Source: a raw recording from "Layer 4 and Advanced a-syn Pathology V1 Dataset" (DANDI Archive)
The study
The authors injected alpha-synuclein preformed fibrils, which seed Lewy-like aggregates, into mouse primary visual cortex (V1) and imaged neuronal calcium there in living mice, in layer 4 at 3-6 months and at an advanced stage of pathology in another line.

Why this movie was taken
It is one of many raw runs collected to follow V1 activity after injection; it was not chosen for its content and may be uneventful. It shows live Scnn1a-Cre:GCaMP8s mouse 1151, 4 months after injection; the file does not say whether it received fibrils or was a control. The run is labelled DG, read as drifting gratings; stimulus times are not stored. Two-photon imaging of GCaMP8s, targeted mainly to layer 4 excitatory neurons, which brightens when they fire and does not label aggregates. Left: fluorescence, fixed contrast. Right: same field, dF/F above each pixel's 30th percentile in this clip, 0% (black) to +53% (white); fine speckle is noise, embossed edges are tissue motion. Raw rate 10 Hz, 4 frames averaged, so 0.4 s per frame, 150 frames, 0-59.6 s; an excerpt (raw frames 744-1343 of 1500). Rigidly aligned (largest shift 1 px) and smoothed; bleaching not corrected. Spatial scale not recorded; the picture may be rotated or mirrored.

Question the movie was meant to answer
During a visual stimulation run, which labelled cells, if any, change in calcium signal, when and where, and are any changes shared across the field?

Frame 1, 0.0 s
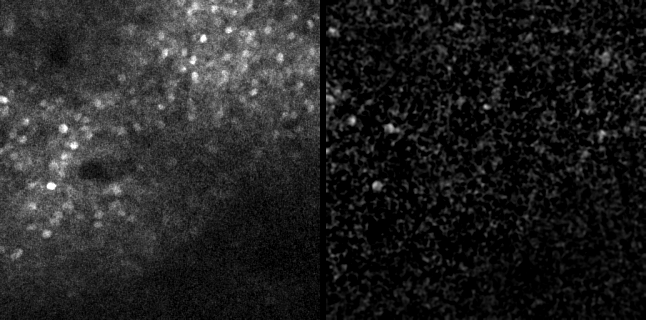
The labelled cells are mainly layer 4 excitatory neurons of mouse V1, the main cortical targets of visual thalamic input, which pass that signal on, largely to layer 2/3. When one fires, calcium enters through voltage-gated channels and GCaMP8s brightens within tens of milliseconds, then fades with a half-decay near 200 ms in mouse brain (PMC10060165), or longer after a burst. At 0.4 s per frame, a transient therefore reports recent spiking but cannot separate a few spikes from a burst. In other two-photon work, about 90% of layer 4 neurons in mouse V1 responded to some drifting grating (PMC7092962), each favouring certain orientations and directions, so the active set should change with the stimulus. Seeded alpha-synuclein could alter this activity, but this animal's treatment is unknown and aggregates are not labelled.

Right now the network is mostly quiet, with a few neurons active independently. Labelled somata crowd two patches separated by dimmer tissue, probably because the imaging plane cuts layer 4 obliquely or expression is uneven; the dark gap beside one patch is probably a blood vessel. In that patch, three separate somata stand modestly above their own baselines, including one of the two brightest cells, while most equally visible neighbours do not. Resting brightness thus does not by itself mean firing, since it also reflects indicator level. No field-wide rise suggests shared activation, and without stimulus times these cells cannot be called visually driven.

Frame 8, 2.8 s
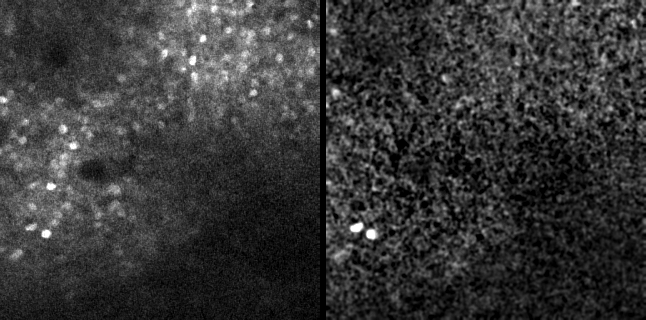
Two neighbouring neurons at the far end of the patch beside the presumed vessel begin strong firing bouts about one frame apart. The one with the dimmer resting signal rises by 2.0 s; its brighter partner starts at 2.4 s and reaches the ceiling by 2.8 s, so both now exceed +53%. A third soma nearby rises more weakly. The staggered starts could reflect shared thalamic or local input reaching threshold at different times, or chance; 0.4 s frames cannot show whether one drives the other.

The cells active earlier have passed their peaks. The bright soma among them faded first, by 2.0 s, while its two companions strengthened until 1.6 s before weakening, and one neuron in the other patch gave a brief transient at 1.6 s. Active membership is thus turning over within seconds.

A weak, diffuse rise also spreads across the labelled tissue. It is faintly present from 1.6 s in the patch away from the vessel, then climbs everywhere from 2.4 s, least in the dimmest region. It probably reflects summed calcium in dendrites, axons and out-of-focus cells, as with shared visual or arousal-related input, though slight axial movement could contribute. Most somata do not join strongly.

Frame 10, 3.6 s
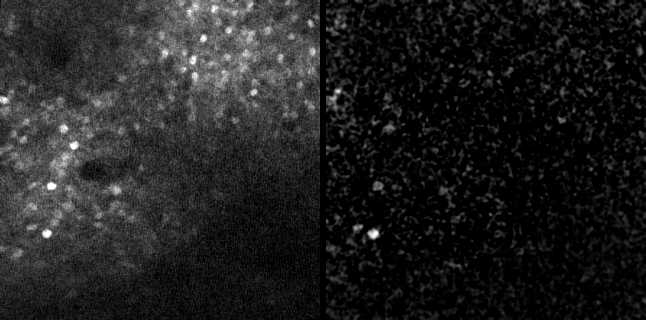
The shared rise ends while individual neurons follow their own time courses. The diffuse neuropil signal falls at 3.2 s and is nearly gone by 3.6 s, so it lasted little more than a second. That fits a brief common input followed by calcium clearance and release from GCaMP8s. The tissue sits close to its usual position in both frames, so sideways movement explains little of the fall, though a change in depth cannot be excluded.

The two strongly active neighbours now separate. The dimmer one stays high at 3.2 s and then drops sharply, so its bout has probably ended and pumps are clearing calcium. The brighter one dips at 3.2 s and recovers at 3.6 s while the tissue around it dims, suggesting renewed spiking. Different input timing or inhibition could produce this divergence, and it argues against tight coupling between them.

A neuron at the patch's outer edge peaks at 3.2 s and then weakens. The bright soma that had faded first is again modestly raised at 3.2-3.6 s. Most other somata stay near baseline.

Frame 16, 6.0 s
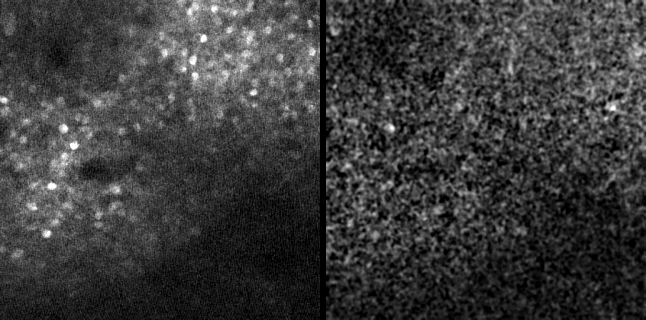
The network goes quiet, then a second, stronger shared rise builds. The neuron that rebounded at 3.6 s stays high at 4.0 s, so that rebound was probably renewed spiking rather than motion. It drops sharply by 4.4 s as calcium clears, and few cells remain above baseline at 4.8 s.

From 5.2 s diffuse signal returns, first mainly in the patch away from the presumed vessel, then strongly in the vessel-side patch at 5.6 s, and across both by 6.0 s. It is weakest in the dimmest tissue, as expected from summed neuropil calcium. The somata lie almost exactly in register at 6.0 s, so lateral movement does not produce this rise, which strengthens the case for common drive. Its return roughly 3-4 s after the first rise would fit repeated visual input or fluctuating arousal, but two events do not establish a rhythm.

Few somata stand out above it. One vessel-side neuron, modestly active at 4.0 s, fires more strongly at 5.6-6.0 s. Another at the other patch's edge brightens at 6.0 s, though its adjacent dark edge suggests some local motion.

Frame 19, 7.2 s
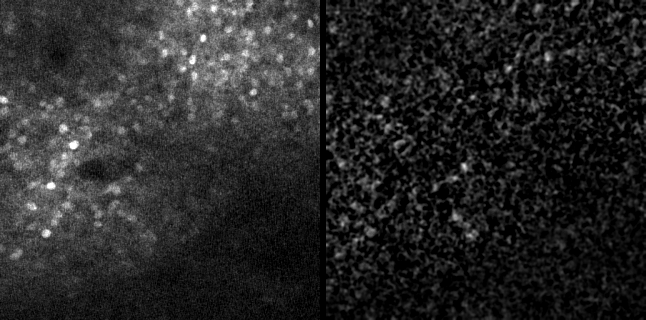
The second shared rise peaks and ends, and the network returns to sparse, cell-specific activity. Diffuse signal is highest across both patches at 6.4 s, weakens at 6.8 s and is largely gone by 7.2 s, so this episode lasted about 1.5 s, longer than the first. Common drive probably persisted longer before spiking fell and calcium was cleared. The final drop is steepest in the patch away from the vessel, while a weak remnant lingers on the vessel side.

The vessel-side neuron that fired at 5.6-6.0 s is already weakening at 6.4 s, just as the population signal peaks, so its bout does not follow the shared rise. The cell at the other patch's edge is still raised at 6.4 s, favouring real calcium over motion alone. Several neurons in that patch stay modestly bright from 6.4 to 6.8 s, and two outlast the shared rise at 7.2 s.

Several faint somata beyond the vessel stand out at 7.2 s; a small focal shift could contribute, so their firing is uncertain.

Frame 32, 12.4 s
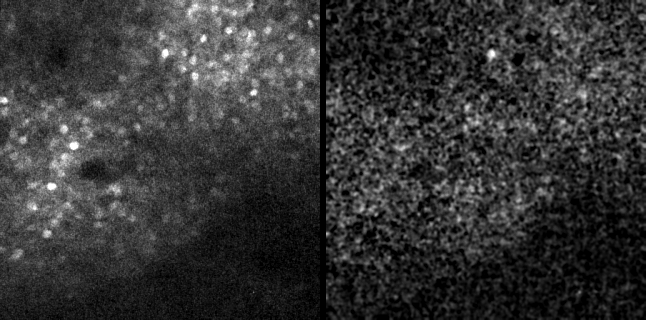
Shared activity keeps recurring, but its spatial balance changes each time. Diffuse signal is high at 8.0 s, strongest in the patch away from the vessel, and almost gone by 8.8 s. It jumps again at 9.2 s, now covering the vessel side strongly too, rises at 10.8 s mainly away from the vessel, is low at 11.6 s, and at 12.4 s extends more evenly across both patches and the tissue between. These uneven intervals weaken the idea of a simple 3 s rhythm, although the rises at 2.8, 6.4 and 10.8 s lie about 4 s apart, which leaves room for a repeating drive with extra events between. Changing visual input or fluctuating arousal would fit.

Individual neurons follow separate schedules. In the patch away from the vessel, one edge cell is strongly active from 9.2 to 10.4 s, mostly while the diffuse signal is modest, and different somata stand out at 10.8 s. A neuron on the patch's inner side is raised at 10.8 and 11.6 s, then clearly brighter at 12.4 s. Beside it, a previously bright soma stays dark while surrounding signal rises, suggesting reduced spiking or a slight focal shift rather than uniform recruitment.

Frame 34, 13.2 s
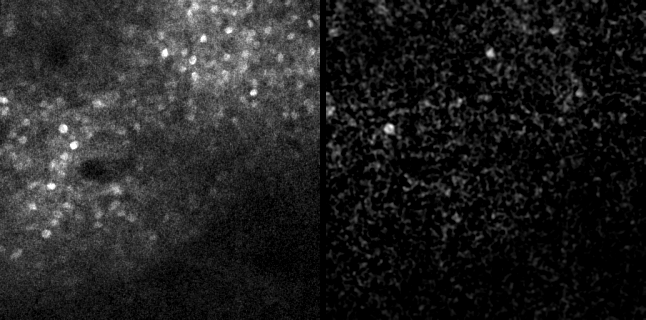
The shared rise collapses within about 0.8 s, while individual neurons keep to their own schedules. Diffuse neuropil signal is clearly lower by 12.8 s and mostly gone across both patches at 13.2 s, consistent with common drive ending and calcium being cleared, though a return from a small axial shift could add to the drop.

The inner-side neuron of the patch away from the vessel stays bright throughout, only slightly weaker at the end. Outlasting the diffuse signal, it is probably still spiking on its own selective or local input. The soma beside it, dark at 12.4 s, is back near its usual brightness by 13.2 s, so its dip was transient; reduced firing and a focal shift both remain possible.

As the population quiets, a vessel-side neuron begins a bout, faint at 12.8 s and strong at 13.2 s. Strong somatic firing is thus not confined to shared episodes.

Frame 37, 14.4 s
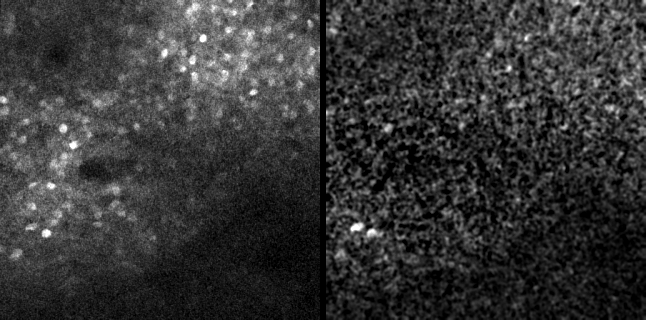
Another shared rise builds within a second of the last one ending, so the quiet gap was brief. The neuropil is still quiet at 13.6 s. Diffuse signal then returns at 14.0 s, strongest in the patch away from the vessel, and covers most of the labelled tissue by 14.4 s, remaining weakest in the dimmest region. Summed calcium under renewed common drive would explain this; the somata are displaced slightly, so tissue movement may add a little. The rise comes 3.6 s after that at 10.8 s, so a drive recurring about every 4 s remains possible.

The same two far-end neighbours of the vessel-side patch that fired together at 2.8 s jump to strong signal at 14.4 s, one of them from near invisibility. Equally displaced neighbours do not match them, so both are firing again. Their repeated joint recruitment makes a shared thalamic or local input likelier than chance.

The inner-side neuron of the other patch stays active through 13.6 s, then weakens slightly as the population rises. The vessel-side neuron that began at 12.8 s stays bright to 14.0 s and then starts to fall, one sustained bout. Neither follows the population trend, so common drive does not set each cell's output.

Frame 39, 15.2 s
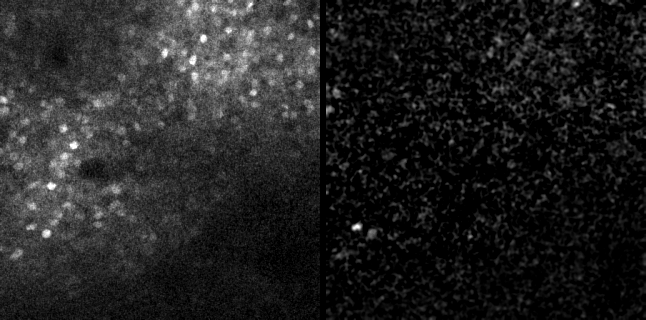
The shared activation ends quickly, but the two neighbouring neurons at the far end of the vessel-side patch outlast it. Diffuse neuropil signal is already clearly weaker at 14.8 s and mostly gone by 15.2 s, leaving a faint remnant in the patch away from the vessel. The episode thus lasted about a second, like the first, fitting brief common drive followed by calcium clearance.

Both neighbours stay strong at 14.8 s as the surroundings dim, which supports real firing over motion. By 15.2 s both have lost roughly half their signal. The cell with the dimmer resting signal still looks much brighter, but mainly because its response was larger, at about 54% above baseline falling to 31%, so their outputs decline nearly together. The fall is slower than the indicator alone would give after abrupt silence, so spiking probably tapers off. A shared input that recruits and releases both would explain this, although the cells separated after their first joint bout.

A soma at the outer edge of the other patch brightens by 15.2 s, possibly a new bout.

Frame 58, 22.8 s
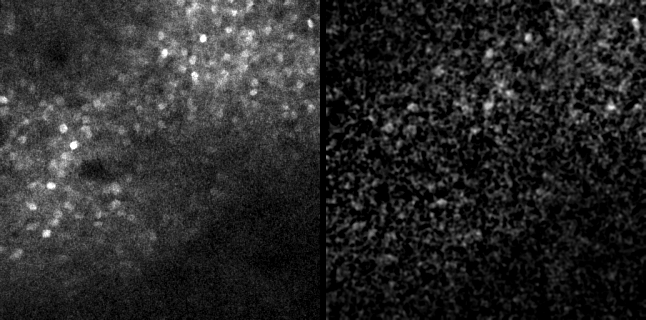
Shared activation recurs with changing spatial balance, while individual neurons join some episodes and not others. Diffuse signal rises briefly at 15.6 s, is low at 16.4 s, raised across the field at 17.2-18.4 s, mainly on the vessel side at 19.2 s and quiet again at 20.4 s. It returns from 21.6 s, peaking at 22.4 s, strongest in the patch away from the vessel. The main rises since the start, at 2.8, 6.4, 10.8, 14.4, 17.6 and 22.4 s, are spaced about 4 s apart on average, with smaller ones between. That favours a repeating drive, such as successive grating presentations, over arousal alone.

One neuron in the patch away from the vessel is already strongly active at 16.4 s, before the diffuse rise, stays strong through 18.4 s and then weakens, so its bout did not need common drive. An inner-edge neuron instead peaks at 19.2 and 22.0 s and dims at 20.4 s. On the vessel side, the dimmer far-end neighbour fires again at 18.4-19.2 s with a cell near it, 4 s after its last bout, while its partner rises later and stays modestly active to 22 s.

The bright soma that was dark at 12.4 s is below its usual level again from 19.6 s through both quiet and shared phases, so a pause in its firing explains this better than a focal shift tied to the shared rise.

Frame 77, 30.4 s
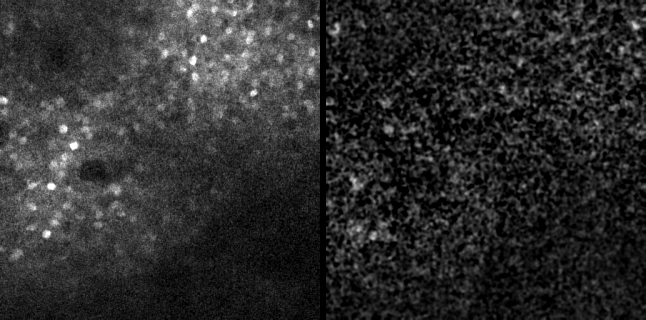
Neighbouring vessel-side neurons fire during a quiet population phase, then weaker shared activation returns with shifting balance. By 24.0 s the earlier diffuse signal has gone, yet one soma is strongly active while its neighbour, one of the patch's two brightest cells, rises more modestly. By 25.2 s that neighbour is the stronger of the two, both weaken by 26.4 s, and the neighbour fires a second bout around 28.4 s. Offset selective inputs, or shared local input with different thresholds, could explain this. The brighter far-end cell is also strongly active around 27.2 s and again near 30.0 s, while its dimmer partner gives only a modest rise at 26.4-26.8 s.

Neuropil calcium rises modestly at 26.4 s, somewhat more in the other patch, is raised on the vessel side at 27.2 and 28.0 s, falls by 29.2 s and returns broadly at 30.4 s. The rises at 26.4 and 30.4 s keep to the earlier spacing of about 4 s, while the vessel-side event between them shows that local groups can be driven separately.

The soma that dimmed at 22.8 s returns to baseline by 25.2 s and fires clearly at 27.2 s, so its low signal was probably a pause in firing. A bright companion nearby has dimmed meanwhile, as separate schedules would produce.

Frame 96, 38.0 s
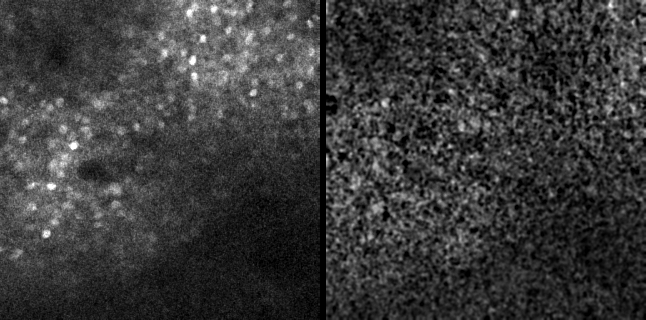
The far-end pair of the vessel-side patch fires repeatedly with different timing while shared activity rises three times. The dimmer cell peaks at 30.8 s and has faded by 32.0 s, while its brighter partner is strong at 31.6 s and strongest at 32.8 s, when the dimmer cell is silent. At 34.8 s both are strong together, 4 s after the dimmer cell's previous bout, and by 36.0 s both are much weaker. One cell thus gives short bouts near successive shared rises, while the other stays active across them; different tuning, or different amounts of local excitation and inhibition on a common input, could explain this. At the opposite end of the patch, one neuron fires strongly from 33.2 to 35.2 s and another takes over at 35.6 s.

Neuropil calcium peaks broadly at 30.8 s, is low at 32.0 s, builds to 34.4 s, most at the outer edge of the other patch, and falls by 36.0 s. At 38.0 s it is high again, strongly through the vessel side and the tissue between. These three peaks are 3.6 s apart, close to the earlier spacing. Few somata stand out at 38.0 s. One previously bright vessel-side soma is dim, but it has been so since about 34 s, and the presumed vessel keeps its outline, so common drive is a better explanation for this rise than a focal shift.

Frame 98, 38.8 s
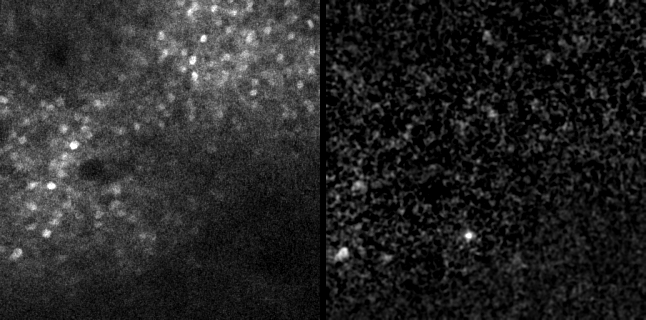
The shared rise collapses as two neurons at the margins of the vessel-side patch begin firing. Diffuse neuropil signal is somewhat lower at 38.4 s and mostly gone across both patches by 38.8 s, as calcium clearance after common drive would give. The tissue is in register at 38.4 s while the signal is still high, so lateral displacement is not what sustains it.

A normally faint soma in the dimmer tissue beyond the vessel rises at 38.4 s, when the signal appears elongated and may include an adjacent cell or process. By 38.8 s it is compact and stronger. A neuron at the patch's far end, which also fired at 18.8 s, is only weakly raised at 38.4 s, then jumps by 38.8 s. Since both brighten while their surroundings dim, a field-wide change cannot explain them; they are probably spiking on selective input. Their near-coincident starts could reflect the same stimulus or chance. A third vessel-side soma is weakly raised, while most neighbours stay near baseline.

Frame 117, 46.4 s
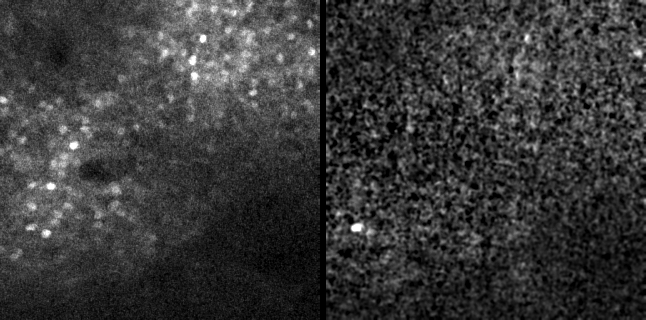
The population passes through its weakest shared rises while a few neurons fire, then a broad rise returns. Both bouts seen at 38.8 s are over by 40.0 s, when neuropil calcium is low after a small rise at 39.6 s away from the vessel. Only faint diffuse rises appear at 42.4-42.8 and 44.4 s, where the 4 s spacing would have placed a strong one, so the drive or the responsiveness varies from one cycle to the next. A bright soma in the patch away from the vessel peaks near 39.6, 42.0, 43.6 and 46.4 s, dimming between. This waxing and waning suggests repeated spiking on selective input, since calcium from a single burst should simply decay. On the vessel side, one bright soma fires strongly at 43.6-44.8 s and one of the patch's two brightest cells at 44.4-44.8 s; both are weaker by 45.2 s.

By 46.4 s diffuse signal spans both patches and the tissue between, strongest away from the vessel, fitting renewed common drive. The dimmer cell of the far-end pair far exceeds this background while its partner is only weakly raised, so local recruitment is again selective, and led by the same cell as at 2.0 s.

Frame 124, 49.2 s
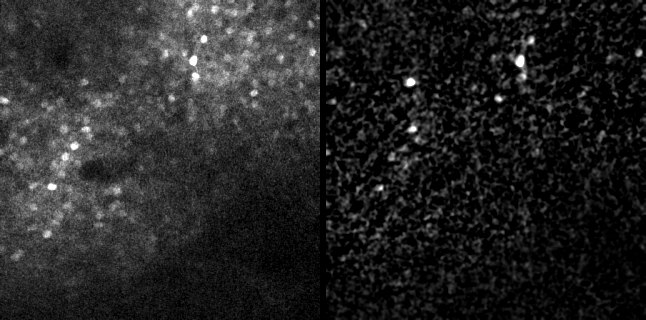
A broad shared activation gives way to sustained firing in a sparse set of neurons spread across both patches. The diffuse neuropil rise persists at 46.8 s, falls at 47.2 s, recovers briefly at 47.6 s in the patch away from the vessel, stays at about half its peak until 48.8 s and is low only by 49.2 s. At the outer edge of that patch, a neuron reaches the ceiling at 46.8-47.6 s before fading. The brighter far-end cell joins strongly by 46.8 s, one frame after its partner, so its recruitment was delayed rather than absent, as in their first bout; the pair then fades together by 48.0 s.

Two other vessel-side neurons emerge at 47.2 s and are strong from 47.6 s, while an inner-edge and a central neuron in the other patch are active by 48.0 s. Their overlapping bouts, outlasting the shared rise, would fit cells tuned to the same grating, though that remains a guess. As the central neuron weakens, the bright soma below it climbs over 48.4-49.2 s, so active membership is again shifting; the signal reaching beyond that soma falls on an adjoining labelled soma, so it is more likely a second active neuron than a dendrite.

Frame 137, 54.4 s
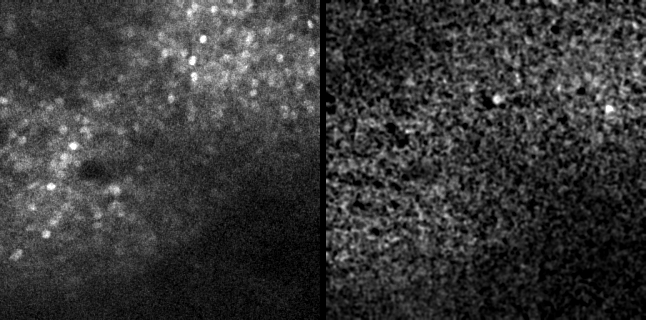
The network passes from selective firing, through one more shared rise at 50.4 s, into its deepest quiet phase so far and then a broad shared rise. The two vessel-side neurons active since about 47 s and the bright soma in the other patch stay strong through 50.8 s, well beyond a single-burst transient, so they were probably spiking repeatedly under sustained input. The dimmer far-end cell fires strongly at 50.4-51.2 s, near the shared rise as in many earlier cycles, and is quiet by 52.0 s.

All three long bouts are much weaker by 52.0 s as neuropil calcium reaches a minimum, but they do not end: the two vessel-side neurons remain raised at 52.4-54.0 s. They therefore span more than one 4 s cycle, which one grating presentation of that length would not explain; a slower input or local recurrent drive might. Even the dimmest tissue darkens at 52.0 s, so a one-frame light-level or focal change may exaggerate that minimum.

Diffuse signal returns at 53.6 s, more on the vessel side, and covers both patches by 54.4 s, 4 s after the previous rise. Dark cell-sized spots and edges show that movement contributes here. The inner-edge neuron, which had faded, brightens again beside such an edge, so its firing is less certain than that of a compact outer soma newly bright in the same patch.

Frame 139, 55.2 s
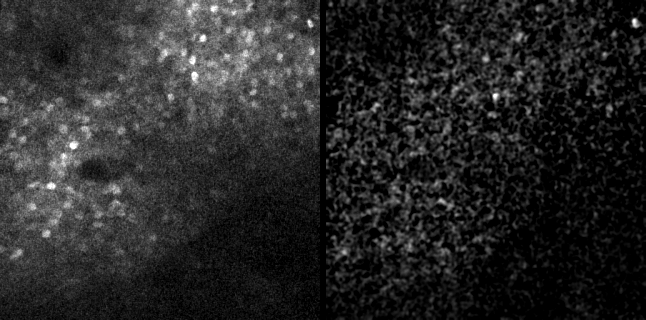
The shared rise fades unevenly as firing passes to a different neuron at the far outer margin of the patch away from the vessel. Diffuse neuropil calcium stays high at 54.8 s, then drops by 55.2 s. The fall is steepest toward that patch's outer side, while a weak remnant persists on the vessel side and near the inner edge. Common drive probably ended earlier or more completely for some local groups, although tissue position shifts from frame to frame here and could also reshape the gradient.

The marginal neuron starts a strong bout by 54.8 s and still stands out at 55.2 s as its surroundings dim, so it is probably spiking on selective input. The compact outer soma active at 54.4 s has meanwhile weakened, consistent with a short burst being cleared.

The inner-edge neuron declines gradually through 54.8 and 55.2 s. Its flickering appearance and the dark edge that changes sides come from the moving tissue rather than from separate bouts. It still exceeds its surroundings at 55.2 s, so some firing probably continues.

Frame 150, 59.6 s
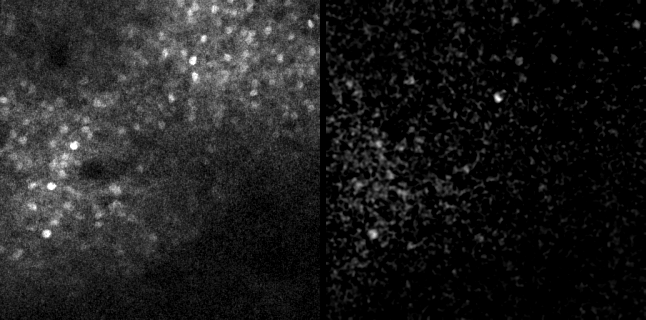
The network passes through a quiet phase and one more shared rise, ending with sparse, cell-specific firing. Neuropil calcium is low at 56.0 and 56.8 s, builds at 57.6 s and peaks at 58.0 s, strongest at the outer side of the patch away from the vessel. It weakens by 58.8 s and is mostly gone by 59.6 s, except for a vessel-side remnant. This peak comes 3.6 s after the last. From 2.8 to 58.0 s the main rises have averaged about 4 s apart, too regular for free-running arousal changes; successive stimulus presentations are the likeliest pacemaker, though their times are not stored. Common drive probably reaches local groups unequally.

The marginal neuron fades at 56.0 s, then regains strong signal by 56.8-57.2 s, before the population peak, suggesting a second bout. The inner-edge neuron stays compact and bright from 58.0 to 59.6 s as its surroundings empty, so real firing is now likelier than motion there. A central neuron fires mainly around 58.8 s. On the vessel side, one soma active at 57.6-58.4 s gives way to the brighter far-end cell, which rises from 58.8 s and is strong by 59.2-59.6 s, a staggered pairing that would fit different tuning or local inhibition.

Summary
Layer 4 excitatory neurons receive thalamic input to V1 and relay it largely to layer 2/3; GCaMP8s reports their spiking as calcium rises. Two activity patterns overlapped throughout the minute.

Diffuse neuropil signal, probably summed calcium in dendrites, axons and out-of-focus cells, rose and fell with a period close to 4.0 s. Its main peaks came near 2.8, 6.4, 10.8, 14.4, 17.6, 22.4, 26.4, 30.8, 34.4, 38.0, 42.8, 46.8, 50.4, 54.4 and 58.0 s, with extra rises between, as at 8.0, 9.2 and 12.4 s. Most lasted one to two seconds, reached at most about 14% averaged over the field and shifted in balance between the two patches; the rise at 42.8 s was very weak.

Within and between these rises, small, changing sets of neurons fired. The same far-end pair on the vessel side fired together near 2.8, 14.4, 34.8 and 46.8 s, and a sparse set stayed active from about 47 to 51 s before the deepest quiet at 52.0 s. At 59.6 s the population was quiet again, with an inner-edge and a vessel-side neuron still active. Activity fluctuated without an evident lasting change in network state.

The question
The movie answers much of it. Some neurons in both patches have compact, strong transients while most neighbours stay near baseline, and a rise of the whole labelled field recurs about every 4 s. About a third of the active somata also vary most strongly at this period after the surrounding signal is subtracted, so it is not only a field-wide brightness change. One far-end vessel-side cell gave bouts, some weak, in 12 of about 15 cycles, all within the same 0.8 s of the cycle.

The same 4 s component appears in other runs labelled as drifting gratings, including another from this mouse, but not in this mouse's spontaneous run a month earlier. Stimulus presentations about every 4 s are therefore the likely cause, although their times are not stored and grating onset cannot be placed within the cycle. In layer 2/3 of other mice, neuropil responds to gratings more reliably than single cells do (PMC5519560). Sideways tissue movement and shape distortion account for only about a tenth of the shared fluctuation; movement matters most near 54-55 s, and changes in depth cannot be fully excluded.

Orientation tuning and any alpha-synuclein effect cannot be judged without stimulus identity and treatment.

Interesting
1. Two adjacent neurons seem to share input but use it differently. The dimmer far-end cell fires at one phase of the 4 s cycle, and its partner often joins a frame later (2.0-2.8 and 46.4-46.8 s), yet the partner also stays active alone across cycles (27-33 s). The timing is fairly certain; shared input with different tuning or inhibition is a guess. Tuning curves from stored stimulus times, then paired recording or interneuron silencing, would test it.

2. Shared rises favour different patches at different times (19.2 against 22.4 s; late remnant on the vessel side at 59.6 s), although the patches usually rise together. Input may reach local groups unequally, for example by retinotopy or stimulus identity. Confidence is moderate. Retinotopic mapping, pupil and running records, and a calcium-independent reference fluorophore would separate these.

3. Some neurons fire independently of the cycle: the inner-side cell outlasted one rise (13.2 s), and two vessel-side neurons stayed active from 47 s into the quiet phase after 52 s, longer than one cycle. Slow inputs or local recurrence could sustain them. The independence is fairly certain; its source is a guess. Comparing cycle-locked and sustained cells across trials, in fibril and control mice with aggregate staining, would show whether the balance is normal.

